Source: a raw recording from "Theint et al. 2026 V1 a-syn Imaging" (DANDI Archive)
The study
Lewy body dementias involve alpha-synuclein aggregates in cortical neurons and impaired visual perception. The authors inject primary visual cortex (V1) of Thy1-jRGECO1a mice with alpha-synuclein pre-formed fibrils, which seed aggregates, or a control solution, then image the awake, head-fixed mice through a cranial window over the following months.

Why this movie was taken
It is one of many recordings, spontaneous or with drifting gratings, at several times after injection. Here mouse 328 faces a black screen 1 month after injection; the file does not say which injection it had. Two-photon imaging of upper-layer V1 shows jRGECO1a, a calcium indicator that brightens when neurons and their processes fire; aggregates are not reported. Left: fluorescence, fixed contrast. Right: rise above each pixel's 30th percentile in this clip, black 0% to white +102%; faint flickering grain is photon noise. The 150 frames cover 0 to 59.6 s, about 0.4 s apart, each averaging 4 raw frames, so faster events are blurred. Pixels are 1.1 µm. The clip is an excerpt (raw frames 791-1390 of 3000), smoothed and rigidly aligned; motion in depth remains and bleaching is uncorrected. No stimulus times apply.

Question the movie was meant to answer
What spontaneous activity do V1 neurons show at this time after injection, for comparison between injection groups and over time?

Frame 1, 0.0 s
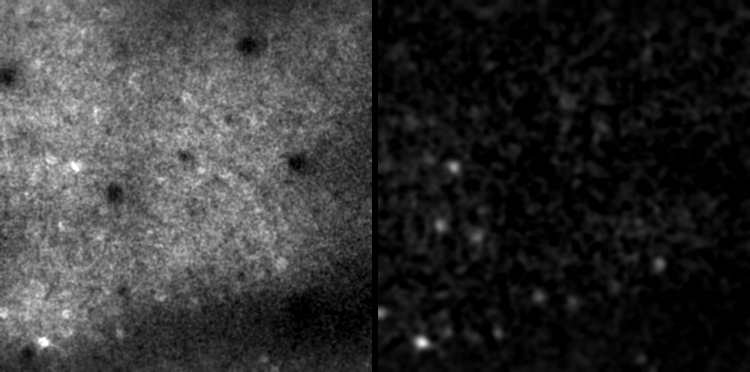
Upper-layer V1 is a sheet of excitatory pyramidal cells and inhibitory interneurons embedded in neuropil, a dense felt of dendrites, axons and synapses. In Thy1 lines mainly the pyramidal cells express the indicator. When such a cell spikes, voltage-gated channels admit calcium, jRGECO1a binds it and brightens, and the signal fades as calcium is pumped out; in V1 of other Thy1-jRGECO1a mice it halved in about 0.11 to 0.18 s after a response (PMC6181368), so a cell that stops spiking can go nearly dark within one or two of these 0.4 s samples. On a black screen, drive comes mostly from recurrent cortical input, residual thalamic input and arousal signals; running alone may add little, since in darkness upper-layer excitatory cells were largely unresponsive to it (PMC5030095). The recording therefore probes the network's own activity. Alpha-synuclein seeding could alter this through synapses or excitability, but this mouse's injection is unknown and one clip cannot show such an effect.

The network now appears sparsely active. Fewer than a dozen compact spots, about the size of cell bodies, stand above their own baselines, the strongest near the lower-left edge of the field, with a few weaker ones above it. These are probably somata in or just after a burst, although a small one could be a thick dendrite. The surrounding neuropil glows diffusely but sits near baseline, arguing against a population-wide event. The round dark gaps are probably penetrating vessels, and the broad dark band probably the shadow of a surface vessel, where activity would be harder to detect.

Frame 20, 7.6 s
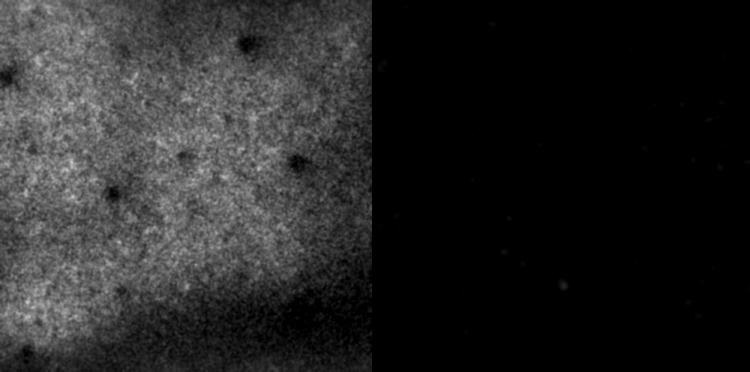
The network passes from scattered firing through two brief, broader upswings into a near-silent lull. The cells lit at the start have mostly faded by 1.2 s. At 2.0 s the neuropil rises by about a tenth with half a dozen weakly bright cells, and is back at baseline one sample later; sparse, changing spots then take turns. At 5.2 s two cells in the upper right brighten strongly, several others join more weakly, and the neuropil rises slightly further than at 2.0 s. This suggests a shared input, perhaps a recurrent volley or arousal change, that drove many axons and dendrites but brought only a few somata to strong firing. By 6.4 s one of the two bright cells is still faintly raised, although the indicator should have cleared by then, so it probably kept spiking a little. A cell beside the left-central vessel fires briefly at 6.8 s.

Now almost no soma stands above baseline and the neuropil has dropped, within one sample, to more than a tenth below its usual quiet level, as expected if synaptic drive fell across the patch, perhaps in a synchronized pause. The vessels keep their places, but a small shift in depth could contribute. Against this lull, the neuropil at 0.0 s was probably mildly active rather than at rest.

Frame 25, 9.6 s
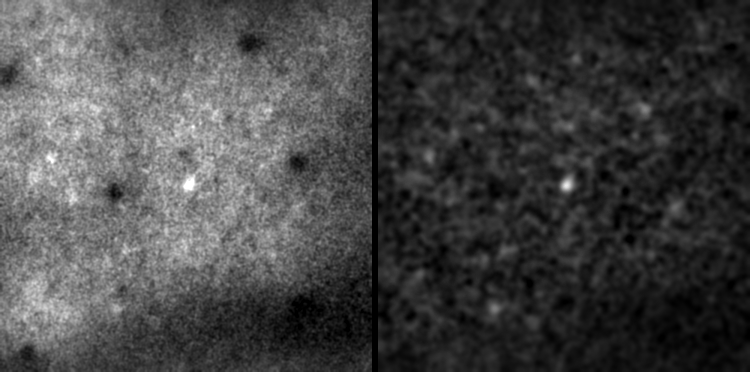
The network leaves its lull in two steps: a few cells fire first, then activity spreads through the neuropil. The patch stays quiet through 8.0 s. By 8.4 s a cell near the lower-left edge brightens strongly, with weaker cells across the field and a patchy neuropil rise. At 8.8 s that cell has largely faded while one beside the left-central vessel peaks. Such a quick fall suggests a short burst whose calcium was soon cleared, and the handover again shows strong firing passing among different cells.

By 9.2 s the neuropil is raised almost everywhere, although somata stand out only weakly, and at 9.6 s one cell near the centre fires strongly over that raised background. Probably synaptic drive has returned across the patch, activating many axons and dendrites, some belonging to cells outside this plane, while few local somata burst. Arousal could supply this drive, but it is not recorded here. The vessel outlines and fine tissue texture blur at 9.6 s, so the tissue itself moved, and motion may account for part of the rise in that sample, though less clearly for the one at 9.2 s.

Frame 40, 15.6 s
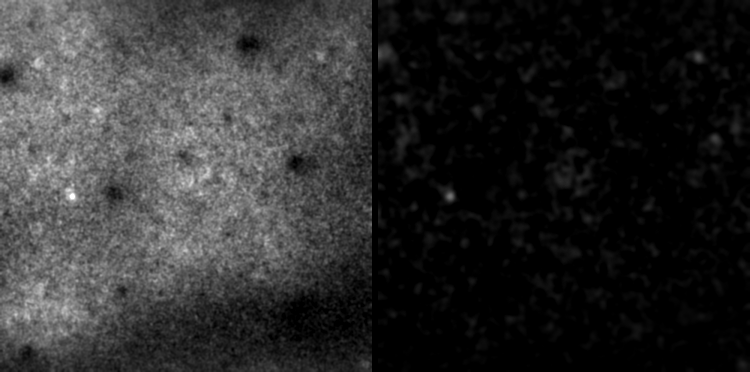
The network drops back to sparse firing as the broad drive at 9.6 s proves brief. By 10.4 s the neuropil is near baseline and the bright central cell only faintly raised, so calcium entry has largely stopped and most of the indicator signal has cleared. A synaptic volley that ended would explain this, although the tissue motion at 9.6 s may have exaggerated the rise and fall.

Activity then passes among small sets of cells. Two adjacent spots beside the central vessel brighten together at 11.6 s and are gone by 12.8 s; they could share input, or be parts of one neuron. A cell near the upper-right edge lights at 14.0 s, peaks at 14.4 s and stays bright through 15.2 s, so it probably kept spiking for about a second, while several others and the neuropil rise slightly; by 15.6 s most have faded.

Some cells seem to recur: the central cell is weakly raised again from 12.8 to 14.4 s, and one left of the left-central vessel from 13.6 to 15.6 s. They may have kept spiking intermittently. However, the fine tissue texture drifts slowly from about 10 s and stays altered to the end of this stretch, so the imaging plane has probably shifted a little, and weak, long-lasting signals like these may partly be somata lying closer to focus.

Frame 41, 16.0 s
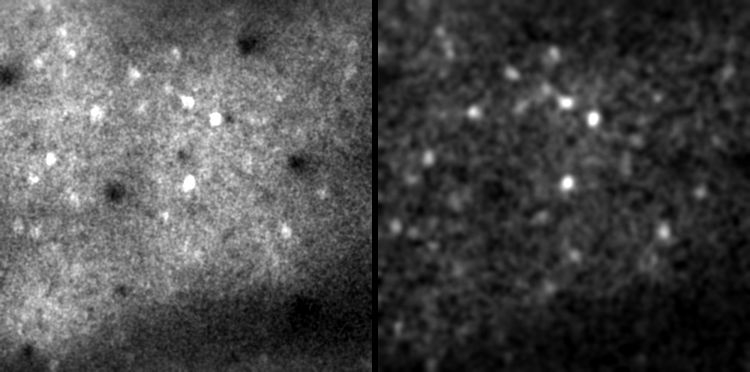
The network jumps from sparse firing into its most clearly shared somatic event so far: within one 0.4 s sample, more than a dozen cells brighten together and the neuropil rises by about a quarter across the patch. Three somata fire most strongly, two near each other in the upper centre and one just below the small central vessel, while weaker ones are scattered to the left and right. In earlier upswings the neuropil rose but few local cells burst; here the drive apparently pushed more of them past threshold, probably through a recurrent volley or an arousal-related input. The sampling cannot show which cell led.

The cell left of the left-central vessel, already lit at 15.6 s, gains nothing and is overtaken by the brightening around it, so the volley did not recruit every cell. The slow drift of the imaging plane that began near 10 s starts to reverse about now, so a few somata may have moved toward focus. The tissue texture changes no more between these two samples than usual, however, while cells and neuropil brighten abruptly together, so shared firing is much the likelier cause.

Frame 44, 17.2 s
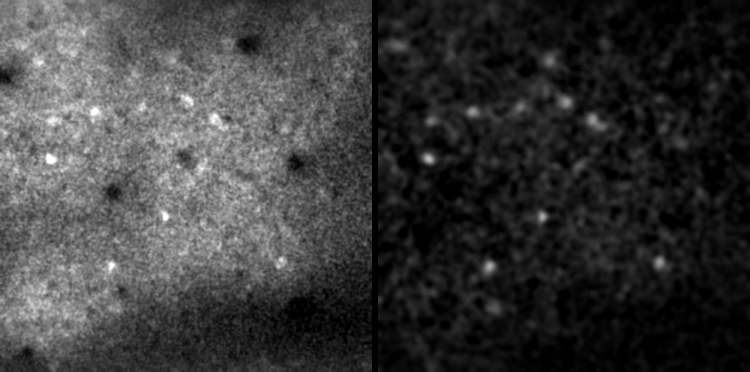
The shared volley collapses almost as fast as it formed, leaving a modest raised background and changing sets of active cells. The neuropil rise falls by half by 16.4 s and then holds at about a tenth above baseline through 17.2 s, so the strongest common drive probably lasted well under a second while weaker input continued. Its three strongest cells part ways: the one below the small central vessel and the left member of the upper-centre pair have lost more than half their signal by 16.4 s, as expected if they simply stopped spiking, while the third stays bright through 16.8 s and fades only at 17.2 s. Since this indicator clears within a sample or two, that third cell probably kept spiking, although its signal may have started above the display's ceiling.

Other cells then take over. One below the centre brightens at 16.8 s and persists, and two lower in the field, left and right, appear at 17.2 s without a further neuropil rise, suggesting local or cell-specific input. The tissue texture eases back over these samples toward its state before 10 s, so a slow change of focus may add to the turnover, but it is gradual whereas the volley's collapse is abrupt.

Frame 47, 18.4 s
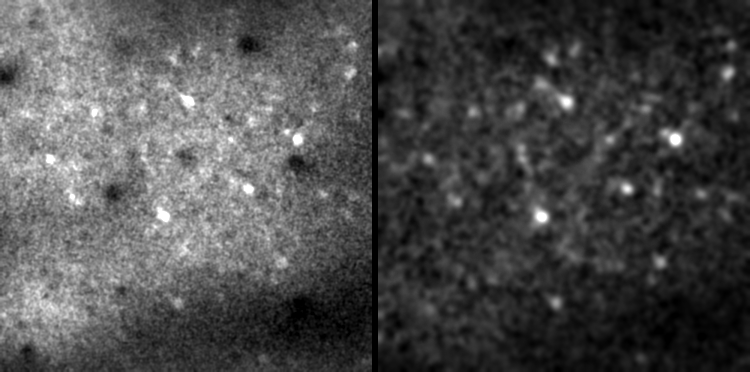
The network fires a second shared volley, broader and longer than the one at 16.0 s. At 17.6 s the neuropil rises by about two-fifths across the patch and dozens of spots light at once, most strongly a trio in the upper centre and a cluster of three near the upper-right edge. Both groups stay bright at 18.0 s, so the drive probably outlasted one sample, likely as recurrent excitation or an arousal-related input. Faint bridges between the trio's members could be dendrites, so these may not be three independent cells.

Recruitment is staggered. The cell below the centre, already active before the volley, climbs to the display's ceiling and stays there through 18.4 s, while one beside the right-hand vessel is only moderately raised at 17.6 s and strengthens in each sample to a peak at 18.4 s. By then the neuropil has fallen partway, and the trio is mostly down to its right member. The tissue texture changes more than usual between 18.0 and 18.4 s, so a small shift in depth may add to that turnover, but such different time courses favour cell-specific spiking followed by calcium clearance.

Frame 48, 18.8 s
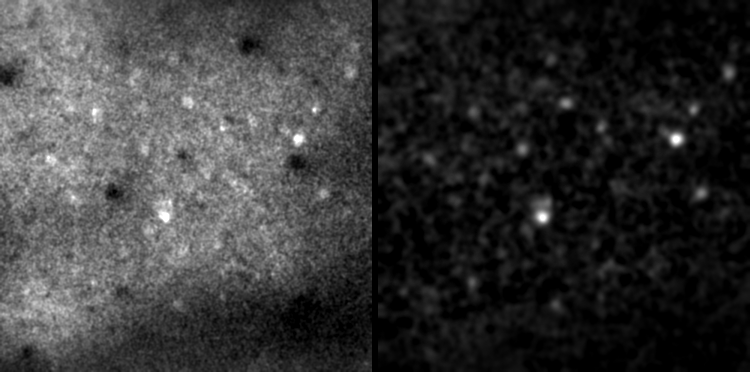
The second volley ends, leaving two cells firing on their own. By 18.8 s the neuropil is within about a tenth of baseline across the patch, so the shared synaptic drive has probably stopped and calcium in axons and dendrites is being cleared. The cell below the centre and the one beside the right-hand vessel stay bright, and since most of their neighbours have dimmed, they probably kept spiking. The trio's right member is now weak, and the bridge to its neighbour has vanished.

The cell right of centre goes from bright to almost undetectable in one sample, keeping about a sixth of its signal. That is what this indicator's decay in other Thy1-jRGECO1a mice predicts over 0.4 s for a cell that has simply stopped spiking (PMC6181368), so no loss of focus is needed, although a small depth change cannot be excluded. A few small spots appear, including one above the right-hand vessel. A fainter patch against the upper side of the cell below the centre could be a second soma, newly active or newly in focus, or that cell's own dendrite.

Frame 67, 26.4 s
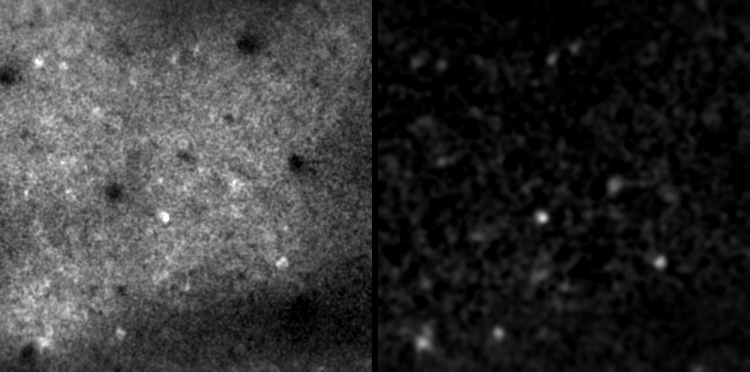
The network returns to sparse firing after the second volley, in which a few single cells burst strongly in turn and no volley occurs. By 20.0 s the two cells that outlasted it have faded, so their spiking has stopped and calcium has been cleared. At 20.4 s several cells toward the left and lower-left edges fire together, two of them strongly, while the neuropil stays at baseline. After a quieter second or so, strong bursts pass between single cells: one in the lower left at 22.8 s, one just beside the central vessel at 23.2 to 23.6 s, and one in the upper left at 24.0 to 24.4 s. The neuropil rises modestly, by up to a tenth, over 23.2 to 24.4 s, probably a weak shared drive, and by 25.2 s the patch is nearly silent, though not as dim as at 7.6 s.

Firing then returns with little neuropil rise: the cell below the centre brightens again from 26.0 s, joined at 26.4 s by one near the lower-right vessel shadow and two near the lower-left edge. Such sparse recruitment suggests cell-specific input or higher excitability rather than a shared volley. The patch seen against the central cell at 18.8 s is absent although the cell itself is bright, which favours a separate soma over its dendrite.

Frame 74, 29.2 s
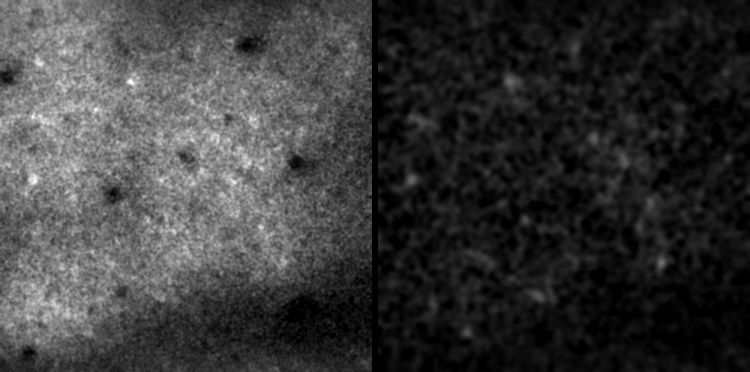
The network falls silent again, then restarts as short bursts handed between small groups of cells, without a volley. At 26.8 s the cell below the centre has mostly faded and its co-active neighbours are weaker or gone, and by 27.2 s soma and neuropil signals are near baseline. That cell keeps about a quarter of its signal after one sample and none after two, as expected from clearance once its spiking stopped, given how quickly this indicator decays in other Thy1-jRGECO1a mice (PMC6181368).

At 28.0 s two spots beside the central vessel brighten with an elongated one left of the right-hand vessel. By 28.4 s the pair is weaker, and the elongated signal peaks about a soma-width closer to the centre, leaving a fainter tail, perhaps a handover between adjacent cells. That cell outlasts the pair through 28.8 s, probably by continued spiking, while a cell below the left-central vessel flares only at 28.4 s.

Now most somata have faded while the neuropil is diffusely raised by about a tenth, suggesting weak synaptic drive that brings few local cells to strong firing.

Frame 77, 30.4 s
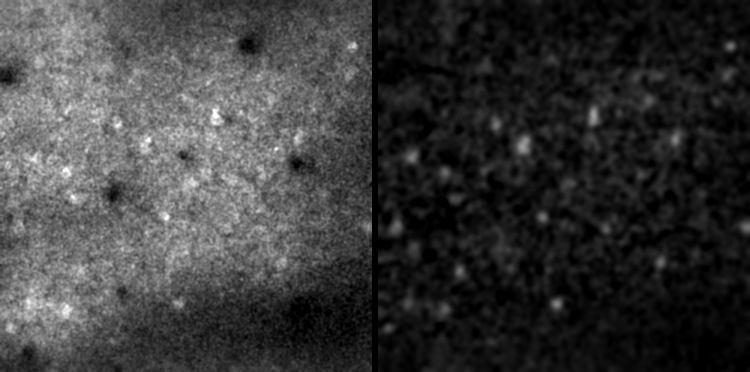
The network fires a third shared volley, and it again recruits much of the group that lit up at 17.6 s, suggesting cells that share strong inputs or connections. At 29.6 s the neuropil rises by more than a third across the patch as the upper-centre trio, two cells near the upper-right edge and the cell below the centre brighten together. Thin straight bridges now link the trio clearly, strengthening the idea that these spots share dendrites or belong to one branching neuron.

The drive is brief. By 30.0 s the neuropil has fallen partway, the trio's apex and bridges are nearly gone and its other two members are faint. Recruitment is staggered: a cell left of the left-central vessel keeps its brightness and so stands out only then, and one above left of the central vessel builds to a peak at 30.4 s, when the neuropil is within about a tenth of baseline. The cell below the centre fades gradually, so its spiking probably tapered off rather than stopping at once.

The abrupt losses need no change of focus, since a cell that stops spiking should lose most of its signal in one 0.4 s sample, and the vessels and fine tissue texture change no more than usual across these samples.

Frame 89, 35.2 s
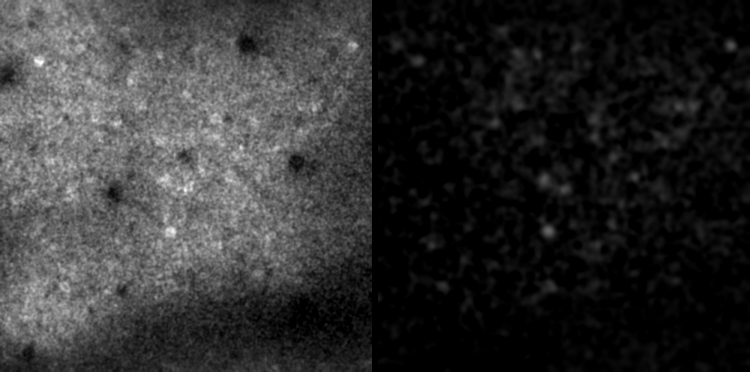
The network falls into one of its deepest lulls, then rebounds in an upswing that recruits a different set of cells. By 31.2 s the cells left over from the third volley have mostly faded, and at 31.6 to 32.0 s the neuropil sits about a tenth below its usual quiet level, so synaptic drive has probably dropped across the patch.

From 32.4 s the neuropil rises again, and the upper of the two cells at the upper-right edge fires strongly through 33.2 s. Other somata join at 32.8 s, including one just left of the left-central vessel and one farther to the upper left. By 33.6 s the neuropil is raised further, but the cell by the vessel has faded, while the upper-left cell persists and a neighbour joins it; at 34.0 s cells below the centre and beside the central vessel light too. The upper-centre trio stays quiet while the edge cell fires, so that cell can be driven without the trio, and shared drive need not engage the same ensemble.

By 34.4 s the neuropil is near baseline, and now only weak spots remain, the clearest below the centre.

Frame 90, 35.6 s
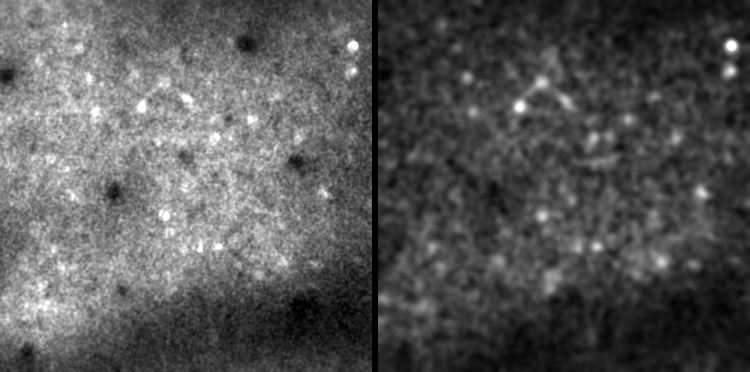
The network fires a fourth shared volley. Within one sample the neuropil rises by about a third across the patch, two cells near the upper-right edge become very bright, and the upper-centre trio returns with its straight bridges, as at 29.6 s. A thin streak beside the central vessel also appears, probably a dendrite passing through the plane that fills with calcium during the volley. Their joint return fits a recurring group that shares strong input or connections, and the bridges again suggest that the trio shares processes.

Just below the centre, the lower cell lit at 35.2 s no longer stands out while a neighbour slightly above it lights up, supporting two separate somata. The lower cell has not gone dark: it is about as bright as before, as is one near the upper-left corner, and both are overtaken by the brightening around them. The vessels and fine tissue texture also change no more than usual at this step, so a change of focus is unlikely to have produced the volley, although the smallest shifts would escape notice.

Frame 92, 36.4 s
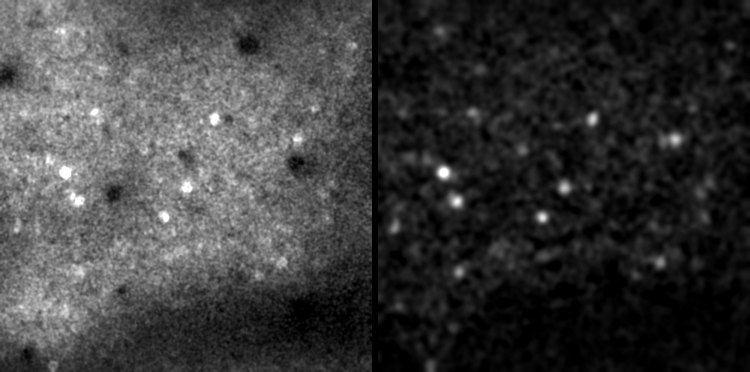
The fourth volley winds down in under a second, and the network returns to firing by a partly different set of cells. At 36.0 s the neuropil is already dimming, and by 36.4 s only about a third of its rise remains, so shared synaptic drive has probably weakened sharply. The cell below the centre stays bright throughout, probably through continued spiking. Two cells left of the left-central vessel appear at 36.0 s and stand out more as the neuropil falls, while one just below the central vessel, faint at 36.0 s, becomes clear at 36.4 s. These late signals could reflect local excitation or cell-specific input outlasting the volley.

The trio's bridges and the dendrite-like streak vanish by 36.0 s, as thin processes would once their calcium is cleared. The upper cell near the upper-right edge drops from very bright to barely visible between 36.0 and 36.4 s, keeping about a quarter of its signal. Clearance explains that if its spiking stopped, because this indicator halves in under 0.2 s in other Thy1-jRGECO1a mice (PMC6181368). With vessels and tissue texture steady, turnover among active cells is the simpler reading than a change of plane.

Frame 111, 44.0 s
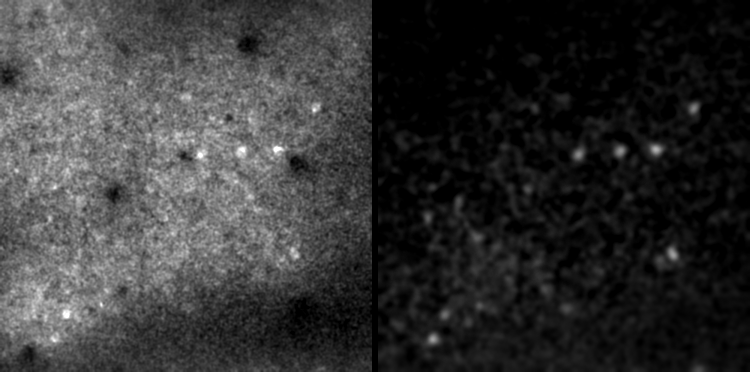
The network drops into another lull, then rebounds in a broad but weak upswing before settling into sparse firing. By 37.6 s the cells bright at 36.4 s have mostly faded while one near the left edge fires strongly from 37.2 to 38.0 s. At 38.8 s the neuropil is below its usual quiet level and nearly all somata are near baseline, so synaptic drive has probably dropped across the patch; the upper cell at the upper-right edge is the exception, firing at 38.8 to 39.2 s without the trio.

By 40.0 s the neuropil is raised everywhere, by about a seventh, with many modestly bright, scattered somata. One in the upper left trails a short tail, probably a dendrite in the plane. The upper-centre trio does not stand out, so this drive again engages a different set.

The rise has subsided by 40.8 s. A cell near the upper-left corner peaks at 41.6 s and is weaker at 42.8 s, while one above the right-hand vessel flares at 40.0 s, again at 42.0 s and more weakly at 43.2 and 44.0 s, fading between, so it fires repeated separate bursts. Now three cells between the central and right-hand vessels light up together without a patch-wide rise, perhaps through shared local input.

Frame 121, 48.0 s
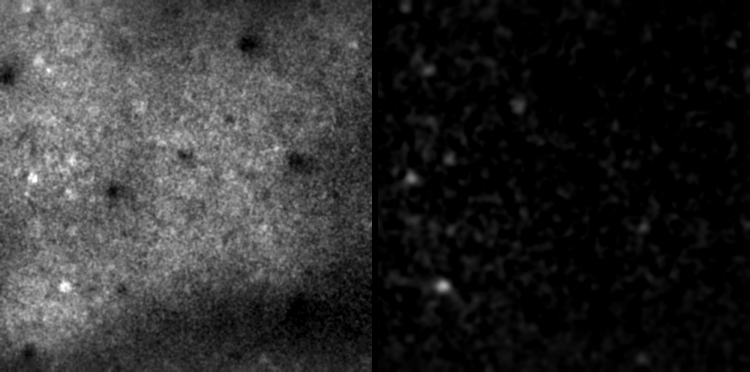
The network stays in sparse firing, with strong activity passing between single cells and no volley in the moments sampled. By 44.8 s two of the three co-active cells are gone and the one beside the right-hand vessel is weak, while a cell just below and left of centre fires almost alone. By 45.2 s that cell has nearly faded and the one by the vessel flares more strongly than before, so it probably fired a second burst. The trio's shared input therefore did not keep its members together.

The neuropil rises slightly at 45.2 s and more broadly at 46.8 s, falling between and afterwards, but few somata join, suggesting weak synaptic drive that leaves most local cells below strong firing. The vessel shadows near the centre blur at 45.2 s, so depth may contribute.

One of a pair below the central vessel persists from 46.8 to 47.2 s. Now the neuropil is near baseline again, and firing is mainly on the left; the brightest cell, toward the lower left, shows faint extensions, possibly dendrites.

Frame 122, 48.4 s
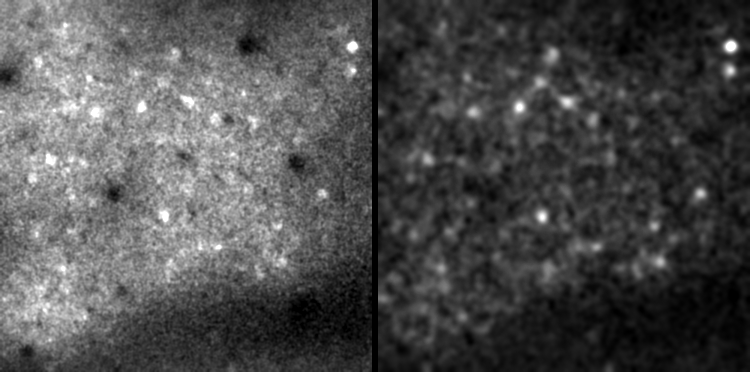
The network fires a fifth shared volley, ending the stretch of weak upswings. Within one sample the neuropil rises by about a quarter across the patch and many scattered somata light together, including the two cells near the upper-right edge, the upper-centre trio and a cell just below and left of centre. The edge pair and trio return together as in the third and fourth volleys, consistent with a group sharing strong input, probably recurrent or arousal-related.

The trio's left member was already faintly raised at 48.0 s, when the other two were not, and now its apex is weaker than the other two. Such independence favours separate neurons, although faint bridges again reach the apex.

The bright lower-left cell of 48.0 s no longer stands out, but it is still raised: it has dimmed only modestly, and the brightening around it now hides it. Vessels and fine tissue texture change no more than usual at this step, so the ensemble's return is more likely renewed firing than the same plane coming back into focus.

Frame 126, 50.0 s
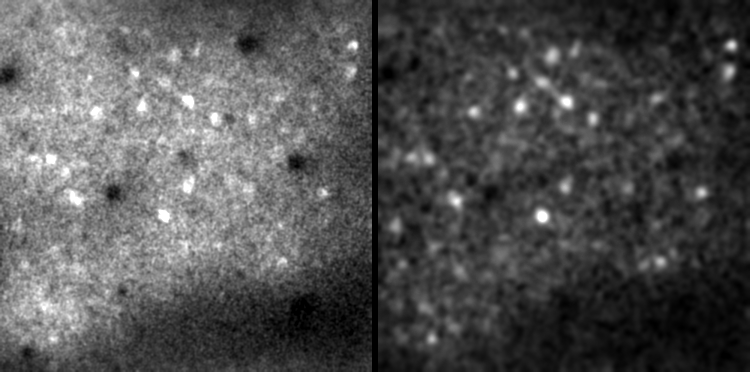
The fifth volley persists longer than the earlier ones, weakening and then surging again about a second and a half after it began. By 48.8 s the upper-centre trio has lost more than half its signal and other cells nearby show instead, including one in the upper right that stays bright through 49.2 s. At 49.2 s the volley is at its weakest and the trio and upper-right edge pair are low, but the neuropil is still raised by about a sixth, so shared drive has dipped rather than stopped. At 49.6 s the pair, the trio's left member and its bridge return as the neuropil climbs, and at 50.0 s the neuropil rise reaches nearly a third. Because this indicator clears within a sample or two, the cells' return implies a second round of spiking, as expected from recurrent excitation or a pulsing arousal-related input.

The vessels and fine tissue texture do not alternate with the ensemble, which argues against one plane repeatedly leaving and returning. The cell just below and left of centre stays bright throughout, probably through repeated spiking. The trio's right member is weak at 49.6 s but strong at 50.0 s, so it can fire later than the left, supporting separate neurons. Now a cell left of and just below the left-central vessel also brightens, suggesting renewed recruitment.

